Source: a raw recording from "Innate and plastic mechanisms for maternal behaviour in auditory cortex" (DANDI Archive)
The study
Isolated mouse pups emit ultrasonic distress calls, and virgin females can learn to retrieve them while co-housed with a mother and litter. The authors imaged excitatory or inhibitory neurons in auditory cortex of females during tones, pup calls and calls morphed in tempo, to ask how much sensitivity to calls is innate and how experience and oxytocin shape it.

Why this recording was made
It is one of many, from mouse NV37 (C57BL/6 female), imaged at baseline and at later co-housing stages. Here she is a pup-naive virgin, before co-housing, hearing prototypical calls (those with the most common interval between syllables). Two-photon imaging in vivo of excitatory neurons; the indicator is not named. One grey panel: a cell brightens as calcium rises with firing. The clip is 59.14 s at about 3.9 frames/s (raw frames 859-1092 of 1220), with a 3-frame (0.8 s) running mean, slight smoothing and fixed contrast. Motion and bleaching are uncorrected, so shifts of the whole field or of focus can mimic changes in cells. Sound times and scale are not stored; the picture may be rotated or mirrored. The excerpt was not chosen for its content and may be uneventful.

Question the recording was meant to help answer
Which excitatory neurons, if any, change their calcium signal while a naive female hears prototypical pup calls, and when?

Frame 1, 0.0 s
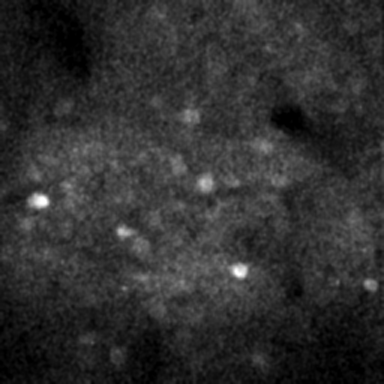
Excitatory neurons in the auditory cortex of a pup-naive virgin female are being watched while she hears prototypical pup calls. In such neurons, sound-driven input arrives from the thalamus and from neighbouring cortical cells, and local inhibition shapes how many spikes follow. Each spike opens voltage-gated calcium channels, and the indicator brightens as it binds the incoming calcium. Calcium clears over hundreds of milliseconds or longer, so a short burst should appear as a quick rise and slower fall. In other studies cortical sound responses are often sparse and vary between trials, so only a few cells may answer any call. The question is whether some do so before maternal experience.

At this moment a few cell bodies stand well above the rest: two very bright ones, a moderate one between them near the centre, and several fainter neighbours. They sit in a diffuse glow of neuropil, the mixed axons and dendrites of many labelled cells. The dark, signal-free patches are probably blood vessels or their shadows. One frame cannot separate firing from high resting calcium or heavy indicator expression; the very bright, compact cells could be any of these. Dim cells may simply be quiet or slightly out of focus. This is therefore only a reference state.

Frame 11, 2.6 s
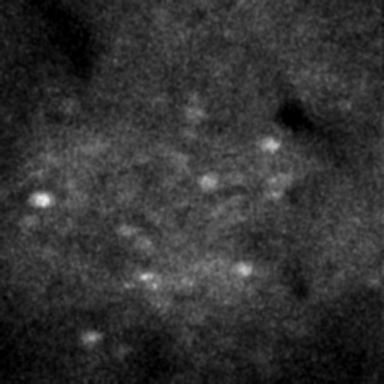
Calcium is moving in opposite directions in different excitatory neurons, so these cells are not rising or falling together. The very bright neuron low in the centre dims over about two seconds, as does the small bright cell left of centre. Both declines begin before the field shifts near the end, so they fit calcium being pumped out after earlier firing, though slow focus drift could contribute. The other very bright neuron, at the far left, barely changes, which suggests high resting calcium, heavy expression or sustained firing.

Meanwhile a compact spot in the lower neuropil and a neuron below it brighten within the first half second and stay raised, probably from new spiking. The spot may be a process or only part of a cell body.

The neuron beside the vessel brightens only as the whole field shifts and its texture changes, so focus could explain that. Without sound times, none of this can be assigned to a call.

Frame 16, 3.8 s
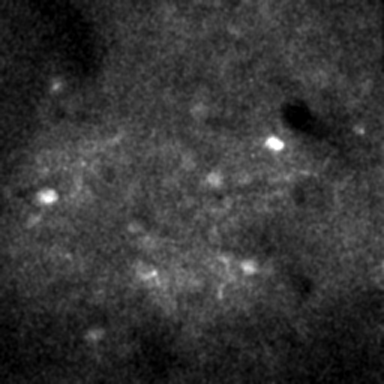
The excitatory neuron beside the vessel may now be firing: its signal rises by about half between 2.6 and 3.1 s as one tissue shift settles, holds there to 3.3 s while the field is steady, then climbs steeply to become the brightest cell by 3.8 s. If it is spiking, calcium is entering faster than pumps and buffers can remove it. The level held in a steady field makes firing more plausible than my earlier focus-only reading, but both climbs overlap tissue movement and so stay ambiguous.

The raised lower spot brightens further, peaking near 3.3 s, perhaps as calcium enters a thin process, before it and the neuron beneath it fall through clearance, focus or both.

A change of imaging depth probably accounts for much else. The ring-shaped neuron below the vessel-side cell fades away, while fine branching processes, probably dendrites, appear beside the low-central neuron as compact spots emerge near the upper-left vessel and at the far right. The low-central neuron dims until about 3.3 s, then partly recovers as the plane changes, which weakens simple calcium clearance as the explanation for its fall.

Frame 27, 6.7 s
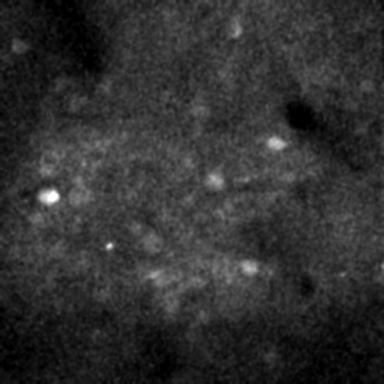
The excitatory neuron beside the vessel is probably clearing calcium after a burst. Its signal, highest at 3.8 s, falls gradually over the next three seconds but is still raised at 6.7 s. A steep rise then a slow decay is what spiking followed by pumping and buffering should produce. The central and low-central neurons hold nearly steady meanwhile, so a general loss of signal is unlikely, but focus could still shape the fall.

The imaged depth does keep changing: the branching processes beside the low-central neuron and the cell at lower left fade, while faint ring-like cell bodies become visible near the far-left neuron. Against that background, a neuron near the top appears by 4.9 s, is strongest around 5.1–5.6 s, then dims. It may have fired briefly or passed through focus. A spot much smaller than a cell body emerges at 5.1–5.6 s and persists, probably a process cut in cross-section. Neither change can be tied to a call.

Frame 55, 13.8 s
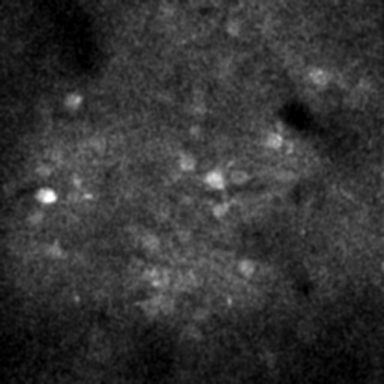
Several excitatory neurons probably fire bursts here, some staggered by seconds and two almost together. A ring-shaped neuron at lower left jumps to a peak near 8.2 s, then fades within about a second. A small cell or process beside the far-left neuron peaks near 9.2 s and is dimmer by 10.2 s. The neuron below the upper-left vessel, only faint at 9–10 s, then more than triples its signal between 10.0 and 11.0 s, stays bright to 12.5 s and falls by 13.8 s. A neuron just below the central one follows within about half a second, rising from 10.5 to 11.3 s with a process attached, probably a dendrite, and then decaying for over two seconds. Rises of a second or less followed by slow falls fit spiking and calcium clearance, and the far-left neuron stays bright throughout, which argues against a field-wide change in signal.

The near-coincidence of these last two could reflect shared input. The central neuron climbs gently from about 11 s, but fine processes and an upper-right cell also become visible at 12.5–13.3 s, so a change of depth is a strong alternative there. The neuron beside the vessel continues its slow decline overall. The whole population does not respond as one, but without sound times call-driven firing cannot be excluded.

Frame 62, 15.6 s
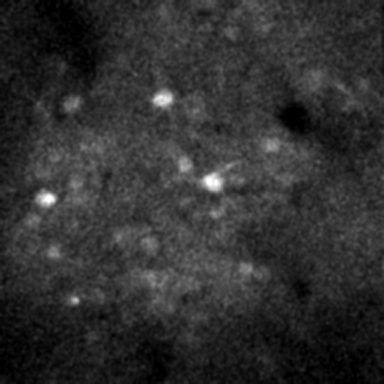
A small cluster of excitatory elements probably fires almost together, and one further neuron follows. The central neuron, the small neuron just up and left of it, and a tiny spot far to the lower left, probably a process, all climb between 13.8 and 14.6 s, while the far-left and vessel-side neurons hold steady. They then part: the small neuron peaks at 14.3–14.6 s and dims, the spot peaks by about 15 s and weakens, and the central neuron reaches the top of the display near 14.8–15.4 s, hiding its true peak. Separate decays after a common rise are what different spike counts and clearance rates would give.

The neuron above the centre begins about a second later: it is scarcely distinguishable from neuropil at 14.3 s, clear by 14.8 s and among the brightest cells by 15.6 s, as calcium entering during a burst would produce, with no decay yet to confirm it.

A process joined to the central neuron stands out, probably a dendrite. Spikes spreading back into it could raise its calcium, but a shift in depth could also reveal it, since the ring-shaped cell beside it, the upper-right neuron and fine lower texture all fade. The close timing could suit shared call input, but nothing here establishes it.

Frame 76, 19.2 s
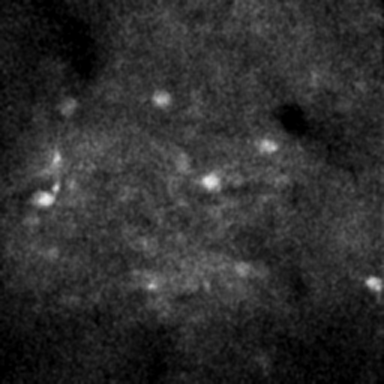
The excitatory neuron beside the vessel probably fires a second burst. Its signal had sunk by 16.9 s, jumps by 17.4 s, peaks near 17.9 s and is falling by 19.2 s. Central and low-right neighbours hold nearly steady during the jump, which favours calcium entry over a focus change and strengthens the case that this cell fires repeatedly. The neuron above the centre peaks near 16.1 s, then dims over about three seconds, supplying the slow decay missing earlier.

Between 17.9 and 18.7 s a cell at the far-right edge and a beaded process beside the far-left neuron both brighten. The process is probably a dendrite, but its parent cell is unclear. Their joint appearance could reflect shared input, yet a depth change could reveal both, and the central neuron's dendrite fades by 18.7 s. The small sideways drift alone cannot explain the edge cell. A lower neuropil spot, bright at 17.9–18.7 s, dims by 19.2 s. Whether calls drove any of this remains unknown.

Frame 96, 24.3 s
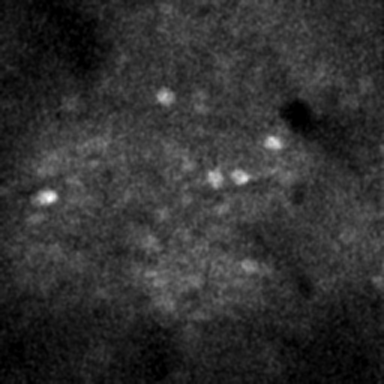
The excitatory neuron immediately right of the central one probably fires a burst at the end of this interval: its body stays faint through 23.6 s, then becomes one of the brightest by 24.3 s. Because a faint cell was already visible there, calcium entry is more likely than a new cell drifting into focus. The field shifts during the jump, but the central neuron dims slightly rather than brightening. The neuron beside the vessel, which had been clearing calcium until about 22.5 s, also climbs by 24.3 s, so the two may share input, though a focus change remains possible.

The neuron above the centre probably fires again, jumping between 20.0 and 21.0 s, then decaying slowly. The beaded process is nearly gone by 21.8 s, whereas the far-right cell fades over the whole five seconds. Thin dendrites generally clear calcium faster than cell bodies, but they also leave focus more easily. No link to calls can be made.

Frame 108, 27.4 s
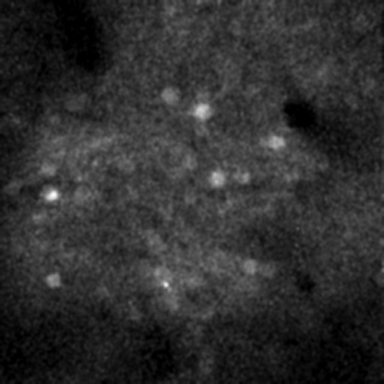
The excitatory neuron immediately right of the central one clears most of its calcium within about a second, fading by 25.3 s and staying faint. The central neuron hides no matching drop, holding roughly steady, so a short burst ending is plausible, although so quick a fall could include some loss of focus. The neuron beside the vessel dims only gradually, so the two cells, bright together at 24.3 s, do not share one time course.

A second group then rises. An upper-central neuron, faint just right of the still-decaying neuron above the centre, climbs from about 26.4 s to become one of the brightest cells by 27.4 s. A lower-left neuron appears and brightens from 26.1 to 27.1 s, and a tiny spot flares in the lower neuropil near 26.9 s, probably a dendrite or other process. This clustering could reflect shared input. Depth is a rival, because the tissue drifts slowly and the far-left neuron becomes more compact. However, the ring-shaped cell beside the far-left neuron has been visible since the larger shift near 24.6 s and does not change as the group rises, which favours calcium entry. No call link can be tested.

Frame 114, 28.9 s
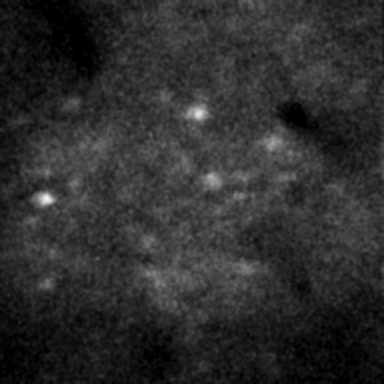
The upper-central excitatory neuron keeps gaining calcium until about 27.9 s while others that rose with it are already falling, so the group does not share one time course. It stays among the brightest cells afterwards, dimming by about a fifth as the tissue moves, which suggests spiking that outlasted its neighbours' bursts. The tiny spot in the lower neuropil loses much of its signal by 27.7–28.2 s, before the field moves noticeably. That suits a thin process, with little volume to clear, after a brief calcium entry. The lower-left neuron dims more gradually, as does the neuron above the centre, which was already falling.

Focus still competes with clearance later: the ring-shaped cell beside the far-left neuron dissolves into neuropil only from about 28.4 s, as the tissue shifts, and a small spot, probably a process, emerges below and right of the central neuron. Averaging across that movement smears cells, so the late dimming of the central and vessel-side neurons is weak evidence of reduced firing.

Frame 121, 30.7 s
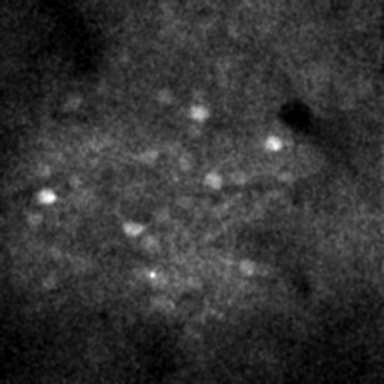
Two excitatory neurons probably begin bursts close together. One, left of and below the central cell, is absent at 29.7 s, faint at 30.2 s and among the brighter cells by 30.7 s. Its ring-like neighbour barely changes during that climb, which favours calcium entering through spiking over a depth change. The vessel-side neuron rises steeply from 30.5 to 30.7 s while the central neuron holds steady, so this is probably another burst in a cell that has brightened repeatedly. Their overlap could reflect shared input, but one pairing is weak evidence.

A tiny spot in the lower neuropil brightens earlier, by 29.4–29.7 s, then dims somewhat. It lies about one cell width up and left of the spot that flared near 27 s, so it is probably a separate process, or another stretch of the same one, taking up calcium at a different time. The upper-central neuron finally begins to dim, possibly as calcium clears.

Ring-shaped cells become crisper as the tissue settles, so focus still contributes. The central neuron's recovery by 29.4 s supports smearing as the cause of its earlier dimming.

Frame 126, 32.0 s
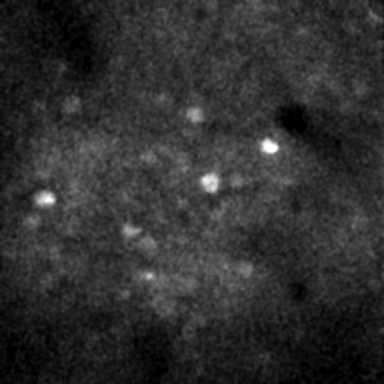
The vessel-side excitatory neuron carries its burst further: calcium climbs until about 31.2–31.5 s, then seems to ease slightly by 32.0 s. The cell reaches the top of the display range, so its true peak is hidden. Its early climb happens while neighbours hold nearly steady, which supports spiking.

The central neuron follows on a different schedule, steady until about 31.2 s and then clearly brighter by 32.0 s. It may have begun firing as the vessel-side cell levelled off, perhaps through shared or relayed input, but a depth change is a strong rival. As it rises, a darker centre shows inside it, probably the nucleus coming into the imaged plane. A ring-shaped cell also emerges far below and a fine process at the upper-right edge, while the neuron to its right fades.

The neuron below and left of the central cell dims from about 31.2 s, a short rise and fall that fits a brief burst. The lower spot dims and blurs, so focus loss probably contributes there.

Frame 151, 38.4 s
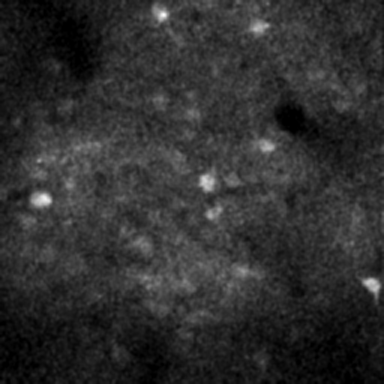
An excitatory neuron near the top edge, toward the right, gives one of the clearest probable bursts so far. It is hidden in neuropil at 32.8 s, among the brightest cells by 34.1 s, then decays over the next four seconds. That fast rise and slow fall fits spiking followed by calcium clearance, and nearby cells do not jump with it.

The central neuron also fires again, probably. It falls by about a quarter after its rise near 32.3 s, then climbs about 50% between 34.3 and 35.8 s, briefly touching the top of the display, and decays again by 38.4 s. The vessel-side neuron keeps clearing its own burst through that climb and the far-left neuron changes little, so this is not general brightening, though a fainter neighbour and its process also sharpen.

Three separated neurons then brighten together between 37.4 and 38.4 s: one at the top edge to the left, with a thin process, probably a dendrite; one at the far-right edge, faintly visible beforehand; and the neuron just below the central one, which more than doubles its signal within half a second. Their coincidence could reflect shared input, with a depth change as the rival, but no call can be assigned.

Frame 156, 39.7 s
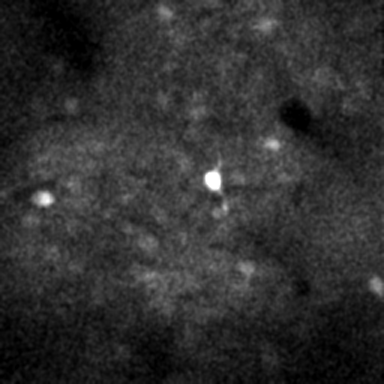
The central excitatory neuron probably fires its strongest burst so far. It brightens slightly by 38.9 s, then steeply by 39.2 s, and saturates the display by 39.7 s, so its true peak is hidden and the frame averaging blurs its onset. The vessel-side and far-left neurons hold nearly steady, which makes spiking more likely than a field-wide change.

Thin processes above and below the cell body, probably dendrites, stand out by 39.4 s. The upper one was faintly visible beforehand, so spikes spreading back into it could have raised its calcium. The lower one reaches the fading ring-shaped cell, but overlap in the image does not show a synapse.

The top-left and far-right neurons that brightened together now dim together. That fits clearance after a brief shared input, but the far-right cell also loses its process and becomes rounder as the tissue shifts, so the depth change remains a strong rival. No call can be assigned to the burst.

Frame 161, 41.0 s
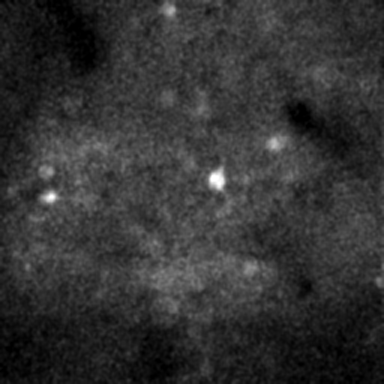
The central excitatory neuron is probably starting to clear calcium after its burst. Its cell body stays saturated until about 40.2 s, then shrinks and dims by 41.0 s, so the start of the decay is hidden. The process below it fades by 40.2 s, before the body visibly dims, which fits faster clearance in a thin dendrite. The upper process lasts longer, so focus may also differ between the two.

A depth change overlaps the decline. From 40.5 s a ring-shaped cell emerges above the far-left neuron, which becomes more compact, much as at 27.4 s. The brain has probably moved back to a similar plane, and this would also explain why the lower-left ring-shaped cell dissolves. The vessel-side neuron holds fairly steady.

The top-left neuron becomes brighter and tighter while the far-right cell fades and slides toward the edge, so their earlier joint dimming is now weaker evidence of shared input. No new burst stands out.

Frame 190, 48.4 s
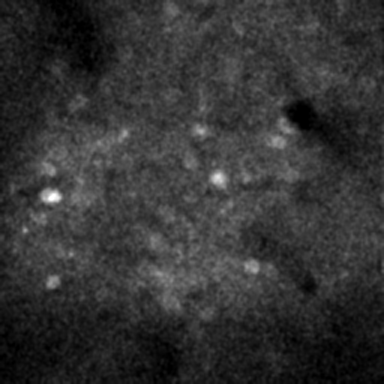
An excitatory neuron just right of the far-left cell probably fires a burst, showing calcium in both its body and a dendrite. Neither stands out at 42.2 s; by 43.5 s a roughly triangular body, suggestive of a pyramidal cell, has a curved process rising from it. The far part of that process fades by 44.5 s, while the body dims slowly until it nearly merges with neuropil at 48.4 s. That order fits faster clearance in a thin dendrite, though focus could also hide it.

The lower-left neuron probably fires too. It jumps between 43.3 and 44.0 s, after the tissue has settled and while the far-left neuron holds steady, then partly decays; its ring shape shows that the plane cuts through its body, so some focus effect remains possible.

The central neuron, briefly brighter at 42.0 s together with the far-left cell as focus returns, keeps clearing calcium to a moderate level by about 45.8 s and then levels off.

By 48.4 s a small neuron just below the upper-central one, a cell against the vessel and an upper-left process brighten together. Shared input or a depth change could explain this; no call can be assigned.

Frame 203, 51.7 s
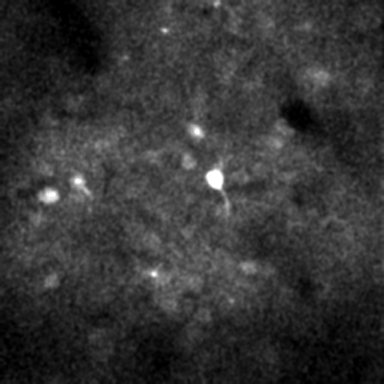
The central excitatory neuron probably fires another strong burst. After a steady moderate level, it is clearly brighter by 51.2 s and saturated by 51.7 s, about 12 s after its strong burst near 39 s. A curved process below it, probably a dendrite, is faint at 51.2 s and then lights up with the body, consistent with spikes spreading into it.

Others join about half a second after the central neuron starts to climb: the small neuron just below the upper-central one, a compact cell or process near the far-left neuron with a thin branch, and the lower neuropil spot. The far-left and low-central neurons stay steady, so this is not general brightening. Such clustering could reflect shared input, or activity passing from cell to cell, but the tissue shifts too, and focus may reveal some processes.

Earlier, the small neuron up and left of the central one and an upper-right neuron with its process both rise from about 50.2 s and peak near 50.7 s, a second probable burst in the former; the upper-right cell then fades. The 48.4 s group separates: the cell against the vessel brightens to about 49.2 s while the small neuron below the upper-central one dims, weakening shared input there. No call can be assigned.

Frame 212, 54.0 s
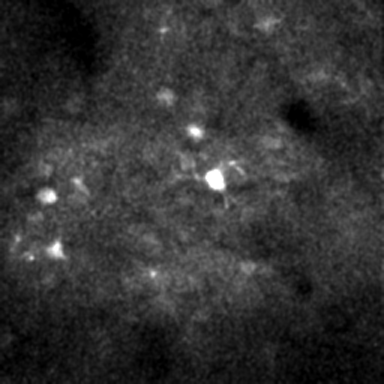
Several excitatory neurons probably begin firing within about a second of each other. A triangular neuron below the far-left cell, suggestive of a pyramidal cell, is absent at 52.7 s, faint at 53.3 s and bright by 53.8 s, along with small spots beside it that may be its dendrites. The neuron near the top edge, toward the right, appears more weakly by 53.3 s, and the neuron above the centre, which rose near 16 and 21 s, follows by 53.8–54.0 s. The far-left and low-central neurons hold nearly steady, so shared input is plausible.

The central neuron stays saturated, hiding any further burst. Its lower dendrite fades while side branches emerge by 53.8 s; renewed spiking could fill these with calcium, but that exchange of processes also suggests a depth change.

Earlier recruits diverge: the compact cell near the far-left neuron peaks around 52.0 s and fades with its branch, whereas the small neuron just below the upper-central one brightens until about 52.2–52.5 s, then dims only slightly, its peak partly hidden because it too reaches the top of the display. No call can be assigned.

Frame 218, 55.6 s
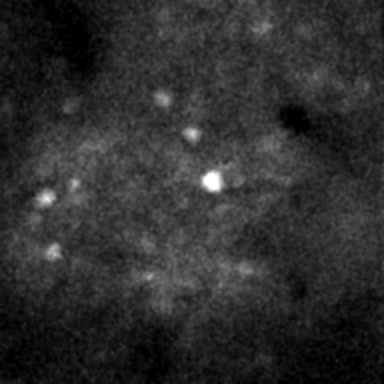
Excitatory neurons that were recently active are probably clearing calcium, and no new burst stands out. The triangular neuron dims steadily from 54.3 s, and the small spots beside it are almost gone by about 55.0 s, so these probable dendrites empty before the cell body, as thin processes with little volume should. The central neuron shows a similar order: its side branches fade between about 54.5 and 55.3 s while its body stays saturated, although the saturated core already begins to shrink, so the start of its decay is hidden. The small neuron just below the upper-central one also declines.

The neuron above the centre keeps most of its signal and the low-central one changes little, so this is not a uniform loss of light. Much of the fading also precedes the clearer tissue shift after 55.0 s, which favours clearance. Focus still contributes later: by 55.6 s the far-left neuron softens, and a faint cell emerges near the upper-left vessel. The cells recruited together near 53.5 s now diverge, so any shared input did not impose a common decay.

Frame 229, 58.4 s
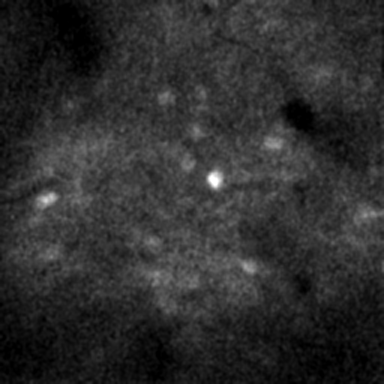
The central excitatory neuron is probably clearing calcium at last: its saturated body shrinks gradually to a small bright core by 58.4 s, over six seconds after its burst. That stay at saturation is far longer than after its 39 s burst, which suggests more spikes or continued firing. The small neuron just below the upper-central one also declines steadily. The triangular neuron clears slowly until about 57.4 s, then drops abruptly until it nearly merges with neuropil; because the far-left neuron loses over a third of its signal in the same second, that last fall is probably loss of focus.

The vessel-side neuron does the opposite, climbing from faint at 55.6 s to clear by 56.6 s, then holding roughly level. Another burst is likely in this repeatedly active cell, but a small cell emerging up and left of the central one by 56.1 s leaves a depth change possible.

Focus clearly matters at the end, when a far-right cell and process appear, the far-left neuron elongates and the tissue shifts together. Across the clip, firing looks sparse, with some bursts staggered, some nearly coincident and a few cells active repeatedly; without sound times, sensitivity to pup calls remains untested.

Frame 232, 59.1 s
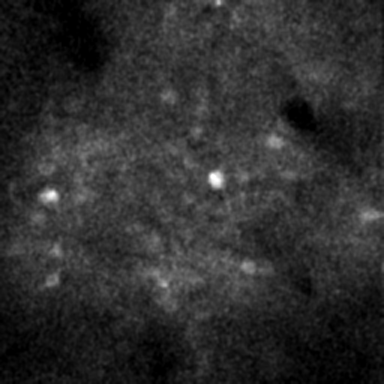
The excitatory neurons show no clear new burst; most of the change probably comes from the brain moving to a different depth. The far-left neuron becomes rounder, more compact and brighter again by 58.6 s, a ring-shaped cell sharpens above it, and the small cell up and left of the central one fades. A lower-left neuron emerges as a dim ring by 58.9 s and strengthens by 59.1 s, while the triangular neuron becomes faintly visible again. The ring's dark centre, probably the nucleus, suggests the plane now cuts through its body, though some calcium entry is possible because this cell has brightened several times before. A tiny lower spot, probably a process, also sharpens.

A similar combination appeared near 27.4 s, so depth probably sets whether these elements can be seen at all. Then, however, the lower-left neuron rose and fell while the ring-shaped cell above the far-left neuron held nearly steady, which focus alone explains poorly.

The central neuron keeps its bright core and the vessel-side neuron stays raised, so neither has finished clearing calcium. With no sound times, no response to pup calls can be identified.

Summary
In auditory cortex, excitatory neurons combine thalamic and local cortical input under inhibition. Spikes admit calcium, which pumps and buffers then remove, so the indicator should rise fast and fall slowly. Over 59 s, a sparse, changing set of cells behaved this way, against a far-left neuron that stayed bright apart from brief dips with focus. The vessel-side neuron brightened repeatedly, near 3.8, 17.9, 24.3, 31.2–31.5 and 56.6 s. The neuron above the centre rose at 14.8–16.1, 20–21 and 53.8–54.3 s, and a top-edge neuron at 32.8–34.1 s. The central neuron rose near 14–15, 32.3 and 35.8 s and most strongly at 39.7 and 51.7 s, with probable dendrites lighting up around both strongest events. Small groups also rose within a second of each other near 11, 14.3, 26.5–27.5, 38, 51.5 and 53.5 s, then diverged. These are probable bursts, since spikes were not recorded. The brain also changed depth, bringing ring-shaped cells and processes in and out of view; the final changes at 59.1 s look mostly like focus, and focus remains a rival for parts of the other groups.

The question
The movie answers this only partly. It shows which neurons probably changed their calcium and when, but not whether calls drove them, because sound times are missing. The best candidates are the vessel-side neuron (17.4–17.9 and 30.5–31.5 s), the neuron above the centre (14.8–16.1 and 20–21 s), the top-edge neuron (32.8–34.1 s) and the central neuron (34.3–35.8, 38.9–39.7 and 51.2–51.7 s), because neighbours stayed fairly steady during most of these rises. The frames at 15.6 and 30.7 s show different cells active. There was no consistent population-wide response, but auditory cortical responses can be sparse and differ widely between neighbours [PMC5830453], so call responses could look similar to spontaneous firing. Innate sensitivity to calls is neither supported nor excluded.

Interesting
1. The central neuron had its two strongest bursts about 12 s apart, and stayed at the display ceiling much longer after the second; it touched that ceiling briefly near 15, 32 and 36 s too. It may have fired more spikes or received stronger input. I am fairly confident of the events, not of their cause. Aligning motion-corrected traces to the sound log, with shuffled times and silent trials as controls, would test call drive.

2. Probable dendrites often dimmed before cell bodies (40.2, 44.5 and 55.0 s), suggesting faster clearance in thin processes. Confidence is low to moderate, because focus and body saturation can produce the same order. Fast volumetric imaging with a structural marker and unsaturated range would separate these.

3. The far-left neuron stayed very bright while others rose and fell. It was just as steady in another baseline recording of the same field, with a different mix of calls, varying by about 5%. That makes heavy expression or high resting calcium more likely than call-driven firing, though tonic firing remains possible. Targeted electrical recording would test tonic firing, while a co-expressed reference fluorophore and lifetime imaging with a suitable indicator could separate expression from calcium level.

